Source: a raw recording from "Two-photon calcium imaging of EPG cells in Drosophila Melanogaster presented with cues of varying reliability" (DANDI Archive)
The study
The authors image EPG (head-direction) neurons in head-fixed Drosophila walking on an air-supported ball, to ask how cue reliability shapes the head-direction signal and how cues are combined and learned. EPG axons tile the protocerebral bridge, a row of glomeruli in which each half maps the full circle of directions.

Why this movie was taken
It is one of many recordings with different cues, not chosen for its content. An adult female (fly 63, 60D05/GCaMP7f) sees a bright stripe rotating in open loop, independent of her turns; stripe speed, direction and position are not in the file. GCaMP7f brightens with calcium, a proxy for activity. Top: fluorescence, mean of 12 planes, so depth is lost. Bottom: same view, rise above each pixel's 20th percentile in this clip, more smoothed; leftover brain movement also shows there. The bridge runs across the frame; the view is rotated 90 degrees and may be mirrored. 0 to 29.88 s, 138 frames, about 0.22 s apart, each averaging two volumes. Rigid in-plane motion correction only; no bleaching correction; fixed contrast; scale not recorded. Ball heading is listed every 1 s to 27 s; it changes by about 1,300 degrees per second for the first 8 s, possibly a tracking error (our inference).

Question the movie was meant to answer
How, if at all, does EPG activity across the bridge change over time while the stripe rotates independently of the fly?

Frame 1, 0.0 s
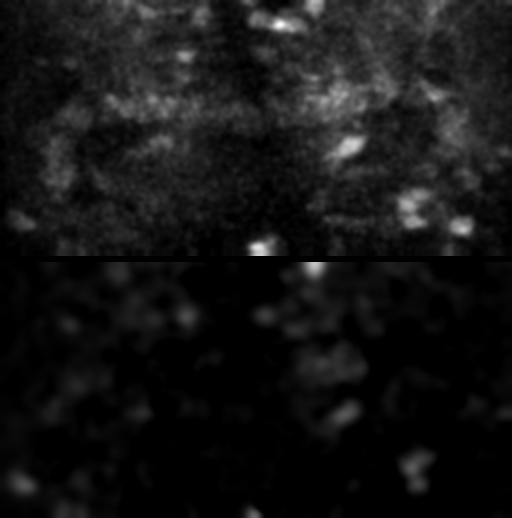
EPG neurons carry the fly's sense of heading. Each has dendrites in the ellipsoid body, a ring where neighbouring cells represent neighbouring directions, and sends an axon to one bridge glomerulus. Known recurrent excitation and broad inhibition sustain one bump of activity on the ring, which normally appears as a peak in each half of the bridge. Turning signals shift the bump, while visual ring neurons tie it to landmarks through plastic inhibitory synapses. Here the stripe rotates regardless of the fly's turns, so the experiment sets vision against self-motion: the bump may follow the stripe, follow the fly, or drift between them.

The bridge appears as a shallow arch of patchy GCaMP7f fluorescence, dim at the midline, with outer limbs bending away on both sides. Activity is now modest and uneven: axons in the inner part of one half are raised above their own baseline, whereas the similarly fluorescent stretch in the other half is not, so its brightness probably reflects resting signal or expression. A faint rise in that half's outer limb could be the partner peak, but is weak. Compact bright spots off the arch are probably cell bodies or other labelled processes, and should not be read as heading. One frame cannot show what drives the bump.

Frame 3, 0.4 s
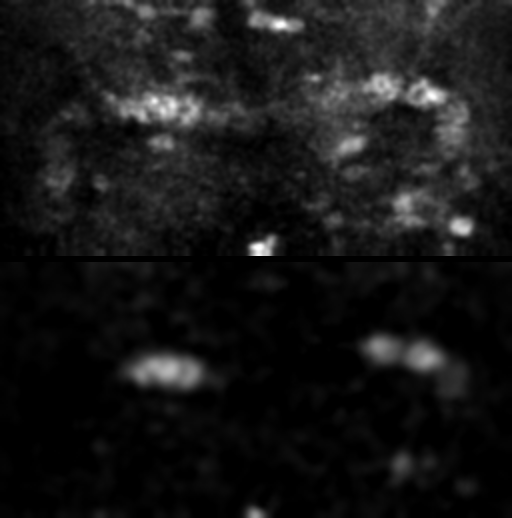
The EPG population now holds one clear activity bump, seen as its expected two copies in the bridge. By 0.2 s, axons in the inner-to-middle part of one half and in two neighbouring glomeruli farther out in the other had risen well above baseline, while most other glomeruli stayed low. The peaks are not mirror images: one lies nearer the midline. That fits a single heading, because each half repeats the map in the same order along the bridge, and broad inhibition probably keeps the rest quiet.

The bump may not have switched on just then. At 0.0 s the half now holding the two-glomerulus peak was raised closer to the midline, and the other half faintly in its outer limb; both rises are gone by 0.4 s. They could be the earlier place of the same two copies, which would then have moved in the same order along each half. Several off-bridge spots changed in the same step, so a brain or focus shift probably contributed and this reading is tentative.

From 0.2 to 0.4 s both peaks nearly hold position. A weak rise in the outer limb beside the two-glomerulus peak hints at outward drift, too small to assign to stripe or self-motion.

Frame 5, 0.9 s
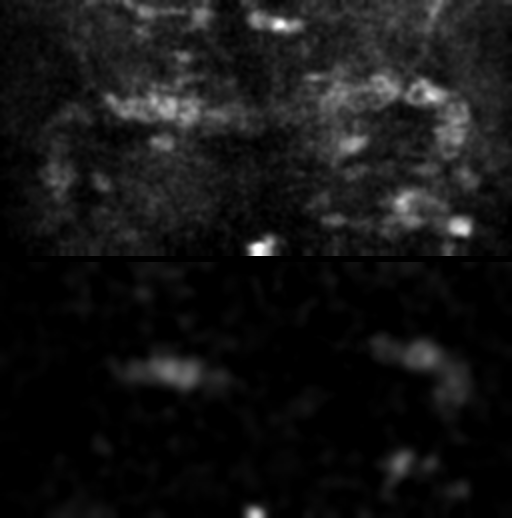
The EPG bump is now moving along the bridge while it weakens, which bears out the earlier hint of drift. In one half, the axons farther from the midline lose calcium first, leaving the inner ones most active with a faint rise beyond them. In the other half, the inner of the two active glomeruli fades as the outer limb rises by 0.7 s, then that activity spreads farther down the limb. One copy moves toward the midline and the other away, as expected for a single heading shifting by perhaps half to one glomerulus, very roughly 20 to 45 degrees.

Probably recurrent excitation is recruiting EPG neurons on the leading side while inhibition quiets the trailing ones. Both peaks are dimmer and more spread by 0.9 s; indicator lag or a focus change could contribute, since an off-bridge spot brightens. At the listed ball speed, a bump following heading would smear within each frame, so it is not tracking those values. The stripe remains a possible driver.

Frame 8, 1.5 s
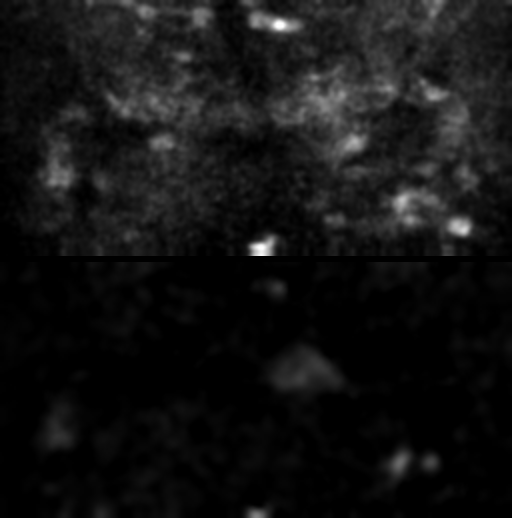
The EPG bump has been relocated around the ring rather than just shifted. By 1.1 s the axons carrying both old copies are almost back to baseline, with only a faint trace in the inner half-bridge peak. By 1.3 s calcium rises in two new places: the innermost glomeruli of the half whose outer glomeruli had been active, and, weakly, the outer limb of the other half. Both strengthen by 1.5 s, still well below the earlier peaks. They are again about half a bridge apart, so they fit a single heading, not scattered activity.

Each half covers the full circle, so the earlier drift could have continued off the end of the map and re-entered at its opposite end. No clear peak appears in between, so an abrupt jump is equally possible: in other experiments, strong input to distant EPG neurons makes the bump jump by competition through inhibition. A focus shift could deepen the loss, but would not easily produce two matched new peaks. Without stripe position, vision remains only a possible cause.

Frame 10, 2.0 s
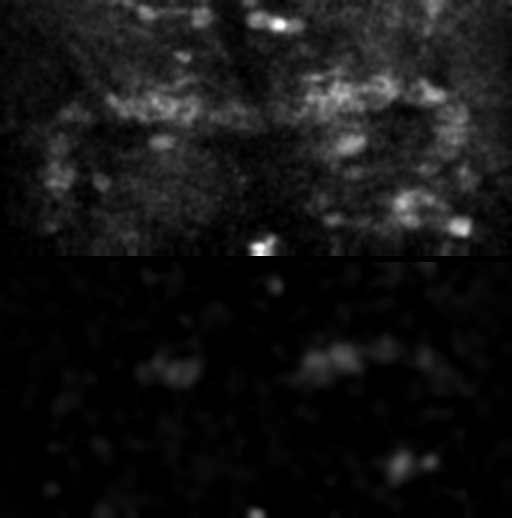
The EPG bump is shifting in the same direction as the earlier drift, but its two copies no longer match cleanly. In the half whose innermost axons had just become active, calcium strengthens and tightens by 1.7 s, then moves about one glomerulus away from the midline by 2.0 s, with a weak rise farther out. In the other half, the outer-limb copy fades slightly inward at 1.7 s. By 2.0 s it is essentially gone, replaced by activity in inner-to-middle glomeruli near that half's original peak.

This repeated direction favours the wrap-around reading of the earlier relocation, without excluding a jump. The second half's shift covers several glomeruli in one step, however, much more than its partner. Perhaps activity is moving to the earlier heading, with the weak farther-out rise as the incoming partner copy and lingering calcium keeping the inner peak visible. The axons between the limb and the inner glomeruli of the second half are also dim throughout, perhaps weakly labelled, which would hide a passage there. Off-bridge structures keep their sharpness, so a focus shift is not needed to explain the mismatch. Whether the stripe drives this stays open.

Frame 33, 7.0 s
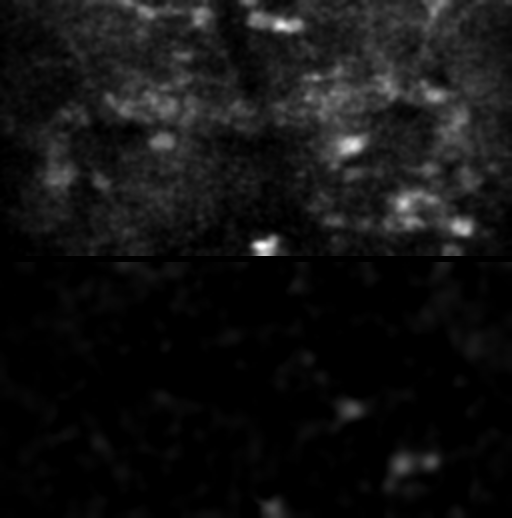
The EPG heading signal is repeating an ordered sequence of positions, with one near silence per cycle, rather than holding one steady bump. At 5.0 s, the bridge axons sit near baseline. By 5.5 s, the inner glomeruli of one half and the outer limb of the other are active. As they dim at 5.7 s, the inner copy shifts outward and the limb copy toward the midline, and by 5.9 s the original pair of positions is active, strongest at 6.1 to 6.5 s. It fades at 6.8 s and is near baseline at 7.0 s.

The same order has recurred since 2.2 s, about 1.9 s per cycle, with silences at 3.1, 5.0 and 7.0 s. All three come as the original pair ends, where the copies would run off the ends of their half-maps; the other passage keeps some calcium throughout. This favours movement around the map in one direction and supports reading the mismatch at 2.0 s as a hand-over. The silent crossing could still be a jump.

Off-bridge spots stay bright through the silences, so whole-field focus loss is unlikely. Recurrent excitation is probably not sustaining the bump by itself here; periodic drive, perhaps stripe-evoked ring-neuron input, could revive it. Without stripe timing this is a guess, and the listed ball rotation is far too fast to match.

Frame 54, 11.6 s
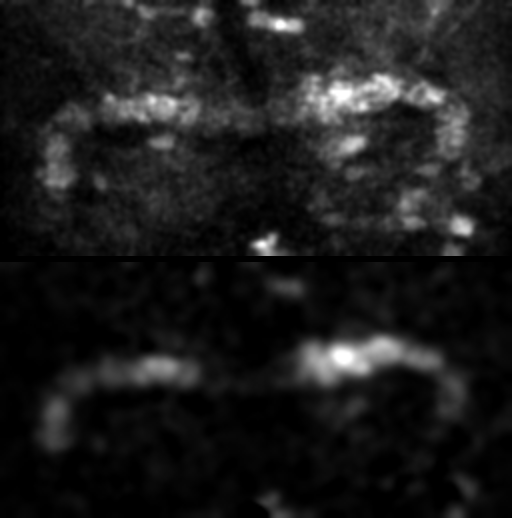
The EPG population now carries a bump two to three times stronger, on the same roughly 1.9 s cycle and in the same order. Near 8 s it was still weak, and the original pair lingered until 8.7 s. At 8.9 s the inner glomeruli of one half and the far limb of the other rise while that pair is still active, the first time this crossing is not silent. By 9.2 s the inner peak has more than doubled. It then passes outward through neighbouring glomeruli to rebuild an intense original pair at 9.8 s, which holds to 10.5 s while its outer copy creeps down the limb. The next crossing, at 10.7 to 10.9 s, again bridges old and new positions, and at 11.6 s the bump is on its next outward passage, as at 9.6 s.

The step is probably neural, because off-bridge structures change little at 9.2 s. Recurrent excitation may now be better able to carry the bump. The erratic ball reading slows just before the step, so a change in walking or arousal is plausible; in other flies bump amplitude rises with turning speed [PMC9729112]. A rhythm that outlasts the suspect ball readings makes stripe-evoked input more plausible, but stripe timing is still needed.

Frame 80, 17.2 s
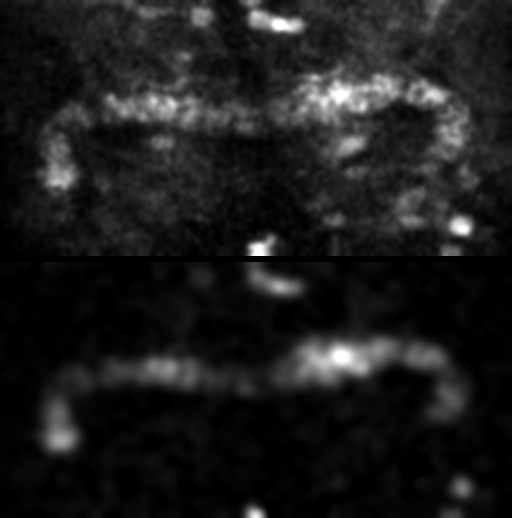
The EPG population is locked into the same two-stage cycle. The axons at 17.2 s nearly repeat the 11.6 s pattern at similar strength, as expected if about three cycles of 1.9 s have passed. Most peaks keep their height, so the input and its mapping onto EPG neurons have probably stayed stable. The exception is the far limb, whose peaks grow by about a third; off-bridge spots brighten over the same time, so a slow depth shift may contribute.

Within a station, the bump creeps. From 16.6 to 17.0 s, the inner-bridge peak strengthens and edges away from the midline, while from 15.7 to 16.1 s the original pair holds and the outer limb gains. Hand-over is faster but ordered. From 15.3 to 15.7 s the inner peak first shifts outward, then the nearest glomeruli of the incoming outer copy approach full strength at 15.5 s while the limb beyond is only about half-way. The old station is still decaying, so many axons are active together. This recruitment in map order fits a rapid sweep blurred by frame averaging and lingering calcium better than a jump, without excluding one. A periodic stripe-evoked drive remains plausible but untested.

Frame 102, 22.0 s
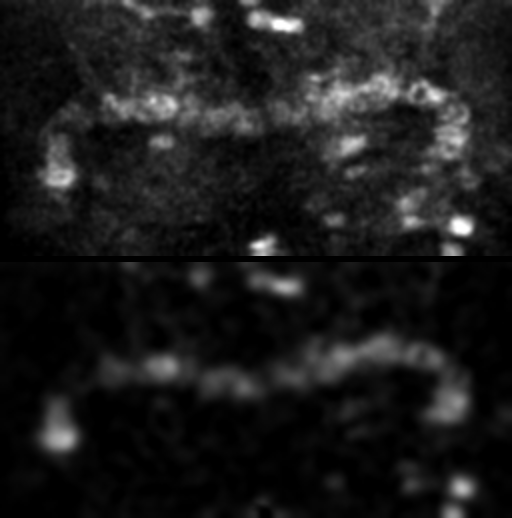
The EPG population keeps the same ordered cycle at undiminished strength: the inner-bridge and far-limb pair is intense from 20.7 to 20.9 s, the original pair from 21.4 to 21.6 s. The dimmer, flatter profile at 22.0 s is therefore a hand-over phase, not fatigue. The bump leaves the original pair at 20.3 and again at 22.0 s, only about 1.75 s apart, yet it reached that pair at 19.1 and 21.1 s, still 1.9 s apart. So the cycle has not sped up; the second stay was shorter, about 0.95 s against 1.1 s.

At 22.0 s, axons at the map's trailing and leading ends overlap. Calcium remains in one half's outer limb and forms a weak hump near the midline in the other, while the opposite ends rise. This fits activity running off one end and re-entering at the other, blurred by lagging calcium, though a jump could overlap in the same way. Recurrent excitation probably rebuilds the peak after each crossing. The listed ball rotation changes sign several times since 17 s while the bump keeps its direction, which argues against self-motion as the main driver if those readings are valid; the stripe remains the better candidate.

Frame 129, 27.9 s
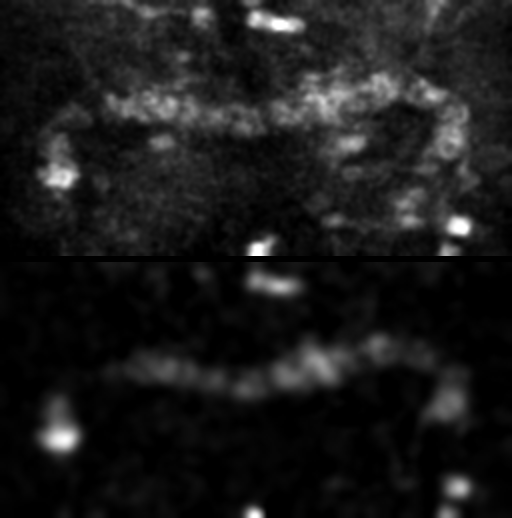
The EPG population still runs the same cycle at undiminished strength, and both of its hand-overs pass through a moment when axons along most of the bridge are active. In one, the bump advances through neighbouring glomeruli: by 26.6 s the inner-bridge peak edges away from the midline as its partner climbs the far limb toward it, at 26.8 s old and new positions are active together, and by 27.0 s the original pair is intense with only a trace behind. In the other, from 27.5 to 27.9 s, calcium flattens across nearly the whole bridge as the inner glomeruli and far limb reactivate, and the total falls about a third below that at 26.8 s.

The ring has no end, so crossing the bridge's ends should not by itself weaken the bump. Perhaps visual drive is weak or shifting abruptly at that heading, with inhibition briefly failing to select one direction; lagging calcium would add to the spread.

Timing points the same way. The bump reaches the original pair at steady 1.9 s intervals, but its crossings back come 1.8 to 2.1 s apart. One heading therefore seems more tightly paced than the other. This regularity suits stripe-evoked drive, but stripe timing is still needed.

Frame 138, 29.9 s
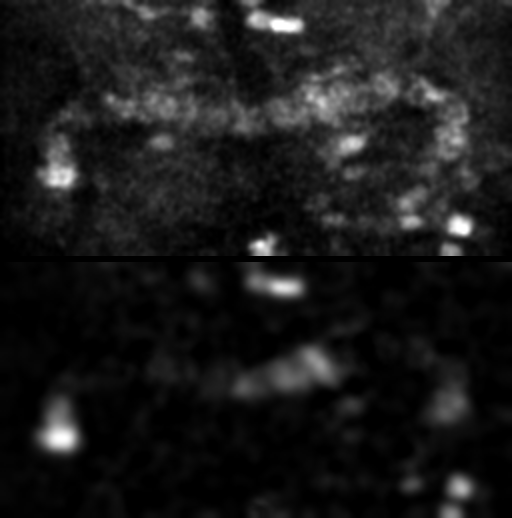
The EPG bump completes another lap of its map and closes the recording mid-crossing. By 28.4 s recurrent excitation has probably rebuilt a sharp peak, as the flattened activity gives way to an intense inner-bridge peak and its far-limb partner. The inner peak then moves outward through neighbouring glomeruli by 28.6 s. At 28.8 s the original pair is already active while the old positions still decay, and by 29.2 s that pair stands alone; the partner's intermediate axons brighten only faintly.

The next crossing is more orderly than the last. By 29.7 s calcium withdraws toward the outer limb of one half and the midline end of the other; at 29.9 s remnants persist there while the opposite ends activate and middle glomeruli stay quiet. This favours wrap-around over a jump, and shows that the broad flattening I stressed at 27.9 s is not a fixed feature of crossing.

Hand-overs remain about 1.9 s apart. If each lap is one stripe turn, the stripe should rotate near 190 degrees per second; only its missing record can test that.

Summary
EPG neurons encode heading as one activity bump on the ellipsoid body ring, copied into both halves of the bridge. Here the bump circles its map in one direction, once every 1.9 s, for the whole recording. Two pairs of positions recur. One pairs inner-to-middle glomeruli in one half with outer glomeruli in the other (0.4, 6.1, 10.0–10.5, 21.4 s). The next pairs the innermost glomeruli of that other half with the first half's far limb (1.5, 5.5, 11.3, 20.7 s). The bump creeps within each position and passes faster between them, recruiting neighbouring glomeruli in map order on the outward passage.

Until about 9 s the bump is weak and nearly vanishes once per lap, as it crosses the ends of the map (3.1, 5.0, 7.0 s). At 8.9–9.2 s it strengthens two- to threefold without a lasting change of rhythm; the kymograph shows 16 pulses. Recurrent excitation and broad inhibition probably shape the bump, while a periodic input moves it. Later end crossings show overlapping or spread activity (22.0, 27.9 s) or an orderly wrap-around (29.9 s), and still dip in total activity.

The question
The movie answers this partly. It shows clearly how EPG activity changes: two matched copies travel repeatedly in a fixed order, seen at 1.5, 6.1, 10.5–11.3, 20.7–22.0 and 28.4–29.9 s. Sampling every 0.22 s leaves some end crossings ambiguous between a fast sweep and a jump, with 29.9 s the best evidence for wrap-around.

The movie alone does not show why the bump moves, but stripe-evoked drive is the best explanation. After 8 s the listed ball rotation reverses repeatedly while the bump keeps its direction and pace. In two recordings of another fly under a rotating stripe, the cycle is also 1.9 s, even while the ball is nearly still. In another recording of this fly it is 3.9 s and runs the opposite way, as expected if stripe speed and direction were varied. A third fly showed no clear cycle, so following is not universal. One lap per stripe turn would mean about 190 degrees per second here; without stripe position this cannot be confirmed.

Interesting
1. Bump strength rises sharply at 9 s while the cycle time holds, so gain and position may be controlled separately. Off-bridge structures change little at that moment, so depth is unlikely to explain the step, though it may add to later slow growth in the far limb. In this fly's other recording the bump strengthens around when the ball begins to turn, and in another fly it weakens while the ball is still, also without a clear change of cycle. Walking is thus the likely cause, consistent with larger bumps at faster turning [PMC9729112], and the first 8 s of ball readings may hide a standing fly. Reliable walking and stripe records would test this.

2. The weak bump nearly disappears only at end crossings, whereas the strong one bridges them with reduced total activity. The ring has no end there, so that heading may receive weak or abruptly shifting visual drive, which recurrent excitation can span only above some level. I am confident of the pattern, less of the mechanism. Varying stripe contrast and silencing visual ring neurons would test it.

3. The bump lingers at two positions, and its timing is uneven: after 9 s it reaches the original pair every 1.86–1.94 s but leaves at intervals of 1.7–2.1 s. Uneven learned ring-neuron weights or limited stripe visibility could pace one heading more tightly. Confidence is moderate, given sampling and indicator lag. Faster imaging of the ellipsoid body across stripe speeds and directions, before and after remapping the stripe's visual offset, would separate these.

